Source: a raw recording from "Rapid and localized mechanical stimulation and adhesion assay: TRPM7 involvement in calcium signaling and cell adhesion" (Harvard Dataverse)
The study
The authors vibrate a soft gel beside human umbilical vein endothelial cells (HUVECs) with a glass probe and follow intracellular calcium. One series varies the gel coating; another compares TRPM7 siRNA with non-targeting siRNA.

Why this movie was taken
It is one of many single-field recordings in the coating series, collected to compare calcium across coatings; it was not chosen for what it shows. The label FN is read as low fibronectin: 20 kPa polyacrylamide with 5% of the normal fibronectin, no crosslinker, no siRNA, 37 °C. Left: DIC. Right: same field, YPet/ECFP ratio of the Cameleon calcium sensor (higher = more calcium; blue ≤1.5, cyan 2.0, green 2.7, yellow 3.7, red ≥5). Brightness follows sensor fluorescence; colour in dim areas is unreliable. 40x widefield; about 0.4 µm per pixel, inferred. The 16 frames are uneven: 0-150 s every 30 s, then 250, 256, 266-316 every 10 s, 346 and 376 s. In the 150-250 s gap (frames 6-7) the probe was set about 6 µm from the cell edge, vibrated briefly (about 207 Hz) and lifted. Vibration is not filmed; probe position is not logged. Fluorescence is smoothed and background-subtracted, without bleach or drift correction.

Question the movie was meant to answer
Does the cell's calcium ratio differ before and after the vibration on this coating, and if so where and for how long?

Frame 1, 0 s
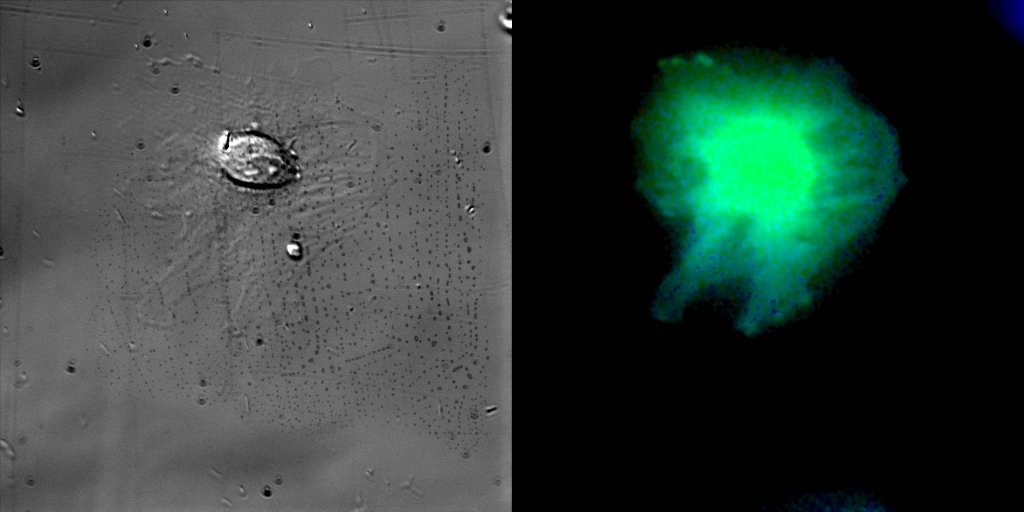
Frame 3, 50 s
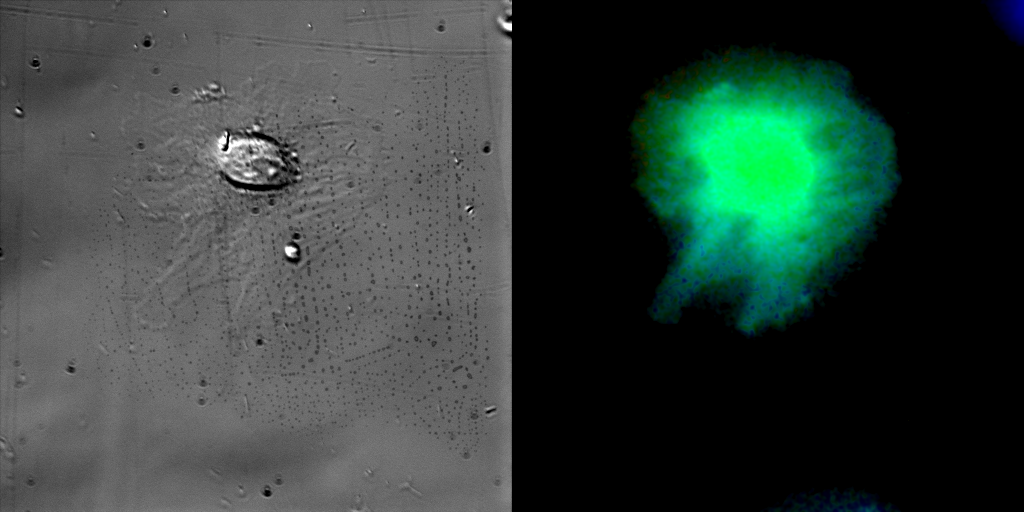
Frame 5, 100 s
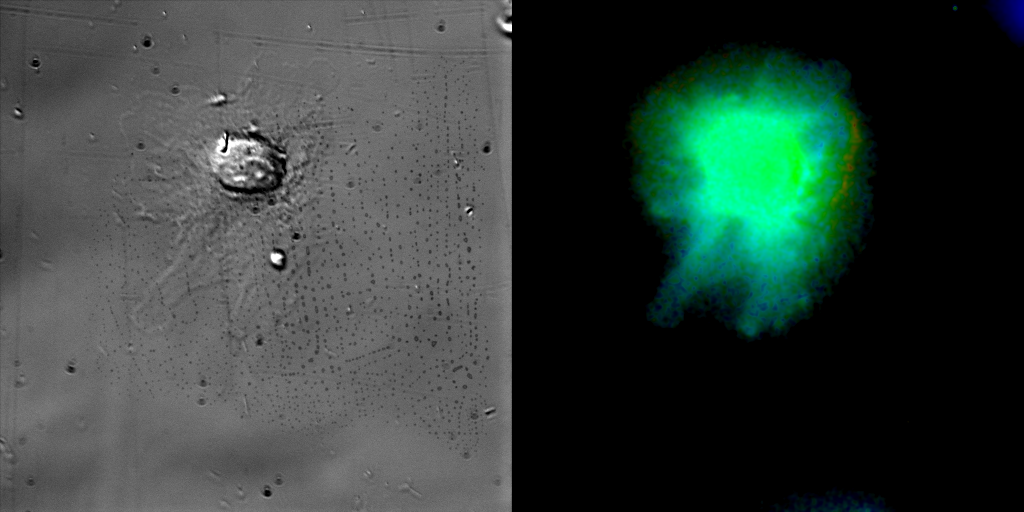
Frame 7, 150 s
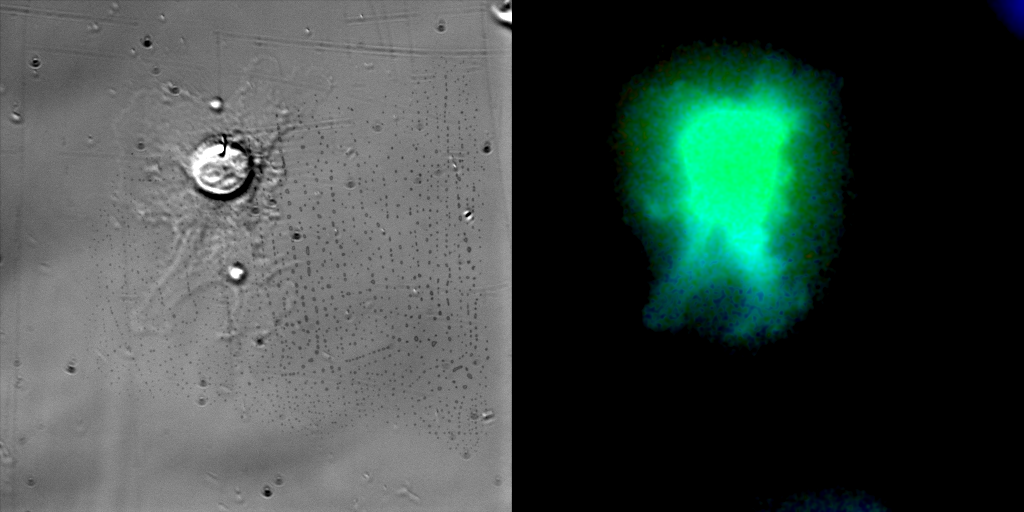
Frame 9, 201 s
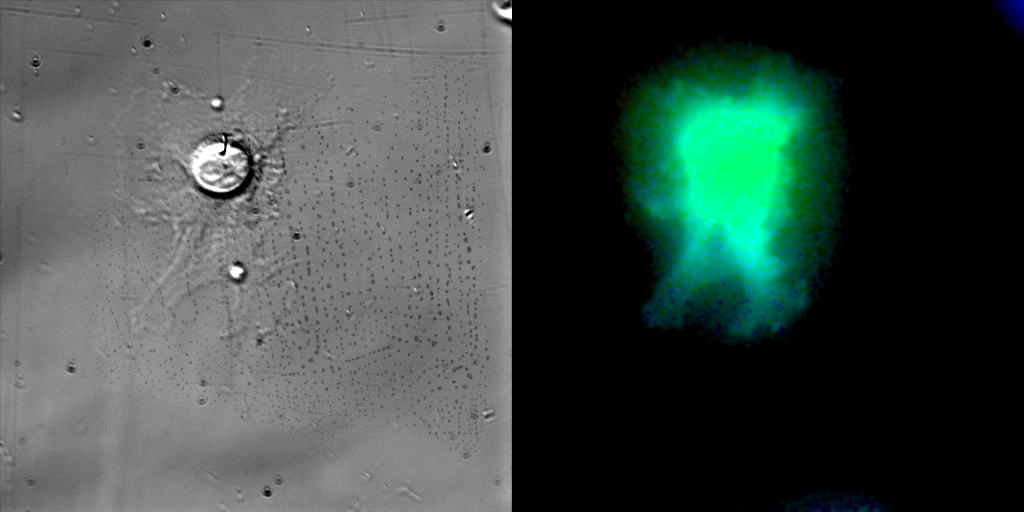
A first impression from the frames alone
One flank detaches and the body rounds up before vibration, with no lasting calcium rise. Seen: the flank margin recoils by roughly 12 µm between frames 4 and 5 and by several more µm by frame 6, before the scheduled stimulus. The nuclear region slides away and rounds into a dome while both extensions hold. The body ratio stays near 2.40 in the same frames. Known: myosin contraction can run through Rho/ROCK without a calcium rise. Inference: either weak adhesions failed under existing tension or contractility rose, and illumination stress is also possible. The stimulus therefore met a cell already changing its mechanical state, which could confound coating comparisons.

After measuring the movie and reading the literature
Cell edge lets go before the test poke
In one of six filmed blood-vessel cells, one side pulled in and the cell rounded up before it was due to be vibrated; calcium in its body stayed flat, while a brief bright rim at the moving edge is more likely a camera-timing artefact than calcium.

The cause cannot be tested here: there are no traction, adhesion, myosin or inhibitor data, and the dark dots that look like gel marks are optical dirt common to the movies. What follows is one cell of six examined.

The event is real. During the first 90 s the right flank crept inward by about 4 um. Between 90 and 120 s it recoiled by about 12 um, and by 150 s by a further 6 um in the fluorescent outline; DIC suggests more. The body rounded (eccentricity 0.70 to 0.25 by frame 6) and its centre slid left, about 12 um by frame 7. The lower extensions held, but the left outline moved left as well. The background brightness step seen at frame 7 is absent through frame 6, so an early probe is unlikely.

Body calcium stayed flat: whole-cell ratio 2.285, 2.313, 2.311 in frames 4-6. The first reader missed a thin rim on the receding flank in frame 5, with a ratio near 3.1 where frame 4 had about 2.2, well above pre-stimulus noise in five other movies. I favour a timing artefact: an edge that moves between two successive channel exposures gives a false ratio. The reconstructed ECFP profile lies 1-7 px inside YPet, and a local shift removes about 55% of the excess variation, against 10-25% in three true calcium frames. But baseline frames lose about 30% too, the fitted shift is weaker at the rim itself, excess scatter remains, and the flank is still slightly raised in frame 6. The paper lists donor before acceptor, which, if it is the order, gives the opposite sign. A local influx therefore remains possible, and smoothing and background subtraction in a dim area could contribute. Sampling every 30 s cannot exclude a short transient.

None of five other movies, three on the same coating, showed a pre-stimulus collapse. That count does not support a coating effect. All five show some local calcium rise after the stimulus and this cell shows none, which fits the reader's warning about confounding but proves nothing from one cell.

The likeliest reading is ordinary: adhesions on one flank gave way under existing tension. Raised Rho/ROCK contractility would look the same. Sudden recoil after adhesion failure is known in other cells (PMC6414652), as is rounding at low adhesion (PMC3086868). The source text read does not mention the event. Its use is as a quality check: look for edge motion before reading an edge ratio. Simultaneous two-channel imaging of spontaneous retractions on bead-marked gels, with and without ROCK inhibitor, would decide.

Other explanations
1. Raised contractility (Rho/ROCK) as the main cause (about 30%). For: whole-body rounding; a fluorescent strand at the top moves inward in frames 1-4, before the snap. Against: recoil is mainly one-sided. Not separable here.
2. Ordinary rear retraction of a migrating cell: overlaps with both; the left outline also moves left, which fits. Not separable in 6 minutes.
3. Illumination stress (about 10%). Against: 0 of 5 other movies collapse; dose per movie unknown.
4. Probe already touching (about 5%). Against: no probe in frames 1-6 and the brightness step only at frame 7.
5. Drift or threshold artefact for the retraction: excluded; DIC and fluorescence agree, lower extensions stay.
6. For the rim: real local calcium influx (about 20%). For: far above noise; the evidence against motion listed above. Against: it follows a steep moving edge; the ratio drops from about 3.1 to 2.2 within 10 px (4 um) in rows 130-150 with a slight reduction inside.
7. For the rim: smoothing, per-frame background subtraction, global channel alignment or colour coding in a dim area (about 15%). Against: brightness at the rim is 0.2-0.45, not near zero.

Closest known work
Nearest opened: PMC6414652 (passages): trailing adhesion failure gives sudden recoil and rapid translocation. Same: tension, one-sided release, body translation. Differs: NIH3T3 and other mesenchymal cells in fibre matrices with matrix recoil seen; no calcium in the passages read. Left as new here: only an unstimulated HUVEC example with a calcium sensor, one cell, mechanism untested.
PMC3086868 (opened in passages): keratocytes on low adhesion are small and round with more variable protrusion and retraction. Differs: fish cells, steady state, no calcium in passages read.
PMC8418531 (opened in passages): noise and background make false ratios at cell edges. Differs: not movement between exposures.
PMC2696040 (not opened; abstract): sequential detection has a lag that matters in highly motile cells.
PMC4422584 (opened): same dataset; bulk adhesion and mean calcium response only.

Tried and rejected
Gel-traction tracking on the DIC dots: the dots are optical dirt shared by all movies. Channel order from the moving top strand: no usable ratio dipole. Profiles in the clipped cell body (14-18% of cell pixels at full brightness) not used. Fluorescent outline as the true edge: haze extends beyond the DIC margin in frames 6-7. An earlier draft said the left edge stayed put; a check shows it moved, and this is corrected. Searches on rear detachment and calcium-independent contraction gave nothing closer.

